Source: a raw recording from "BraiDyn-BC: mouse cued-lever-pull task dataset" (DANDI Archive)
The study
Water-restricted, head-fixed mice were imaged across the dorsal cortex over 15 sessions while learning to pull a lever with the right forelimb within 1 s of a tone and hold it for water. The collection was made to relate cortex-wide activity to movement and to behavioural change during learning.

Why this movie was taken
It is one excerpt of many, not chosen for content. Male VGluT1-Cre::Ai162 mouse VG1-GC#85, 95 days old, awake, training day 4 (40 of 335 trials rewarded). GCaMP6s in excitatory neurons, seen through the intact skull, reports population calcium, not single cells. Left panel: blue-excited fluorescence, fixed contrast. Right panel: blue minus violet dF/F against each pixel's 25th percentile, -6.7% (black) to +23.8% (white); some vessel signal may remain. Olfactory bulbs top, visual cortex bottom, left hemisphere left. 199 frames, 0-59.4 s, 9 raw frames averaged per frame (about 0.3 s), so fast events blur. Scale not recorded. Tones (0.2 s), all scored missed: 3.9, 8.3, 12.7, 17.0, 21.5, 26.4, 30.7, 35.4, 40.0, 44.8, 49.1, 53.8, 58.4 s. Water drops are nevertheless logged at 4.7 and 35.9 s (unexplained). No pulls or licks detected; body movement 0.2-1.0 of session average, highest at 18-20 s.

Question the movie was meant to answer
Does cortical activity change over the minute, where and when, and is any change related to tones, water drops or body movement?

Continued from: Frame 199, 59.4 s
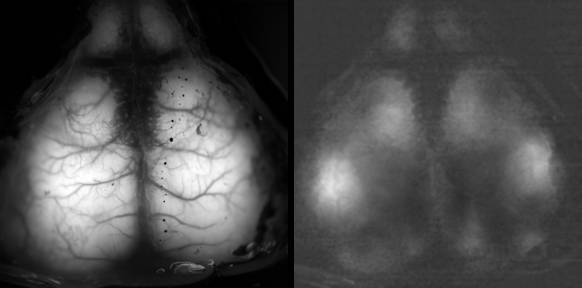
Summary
The dorsal cortex of this awake mouse moves continually among a few mostly symmetrical activity patterns, many replaced within about a second. GCaMP6s shows excitatory populations in M2 and lateral somatosensory cortex, probably including barrel cortex, rising together at 10.8-11.1, 15.0-15.6, 25.8-26.4, 30.6, 39.6-40.2, 42.3, 56.4 and 59.4 s, and falling together at 20.7 s. Anterolateral frontal cortex, probably orofacial, often rises at other times, such as 1.2, 22.5 and 33.0 s. Visual, parietal and retrosplenial cortex dominate at 19.8-20.1 s, near the movement peak. Nearly all areas activate at 33.9, 40.2, 43.5 and 56.4 s; the 33.9 s event collapses within one frame. Deep frontal lows occur at 18.0, 31.8, 36.3, 41.1, 45.6 and 50.4 s, each with rapid recovery. Callosal and corticocortical connections, shared thalamic drive and neuromodulation probably coordinate these patterns, with local inhibition or withdrawn drive ending them; none was measured. Reference is each pixel's 25th percentile, so mild lows are expected a quarter of the time, and incompletely corrected blood absorption may deepen some.

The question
Partly answered. Activity changes throughout the minute in all dorsal regions, and the largest events (11.1, 33.9, 56.4 s) come 2.6-3.2 s after the last tone. Two weaker relations appear. Central, probably limb, trunk or parietal, cortex is higher about 0.6 s after 12 of 13 tones than just before them, most clearly at 49.5-49.8 s. M2 then averages -0.8% at 1.2 s after tones, against about +4% overall, with deep lows after the 17.0 s tone and five consecutive tones from 30.7 to 49.1 s. Only about 1% of shifted alignments give so low a value at that delay, but about 16% give an equally large departure at some delay, so this is suggestive. Not every tone shows it (8.3, 12.7, 53.8, 58.4 s), and part of the 17.0 s low began before the tone.

Body movement also matters. Frontal signal falls as movement rises (rank correlation -0.58 across 2 s bins), the bulbs rise with it (+0.49), and visual cortex does so only weakly. The post-tone M2 low is concentrated in raised-movement bins (-2.3% against +2.7% in the others), so tone and movement cannot be separated at this resolution. The two water drops show no consistent effect. In three comparison clips, two of this mouse on later days, frontal signal did not fall with movement, and the two clips with missed tones showed no such post-tone M2 low; those mice were pulling and licking, so this relation may be specific to this excerpt.

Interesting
1. M2 and lateral somatosensory cortex follow each other closely (correlation 0.94), although left lateral cortex dips largely alone at 23.1 s. They may form one functional network, perhaps tied to whisking. I am confident of the pattern, not its cause. Whisker video and silencing of either area would test this.

2. Frontal silence about 1 s after missed tones, with limb or parietal and visual cortex often still active, clusters when the load sensor is raised. It could reflect a small startle or postural response that suppresses frontal and barrel areas, as running suppresses barrel cortex elsewhere (PMC5883328), or inhibition after strong activation. Low-arousal, slow-wave-like cycling is less favoured because movement is raised. Confidence is low; 34.5 and 44.1 s need no tone. Finer movement timing, pupil size and comparison with rewarded trials would test it.

3. Hemispheres trade strength without a fixed leader: right lateral somatosensory cortex is stronger at 42.3 s, the left at 59.4 s, and the two sides correlate at 0.90 with zero lag at this 0.3 s resolution. Shared thalamic or callosal drive with momentary local differences could explain this. Confidence is high for the absence of a resolved right lead, low for cause. Faster imaging, bilateral whisker tracking and callosal silencing would test it.

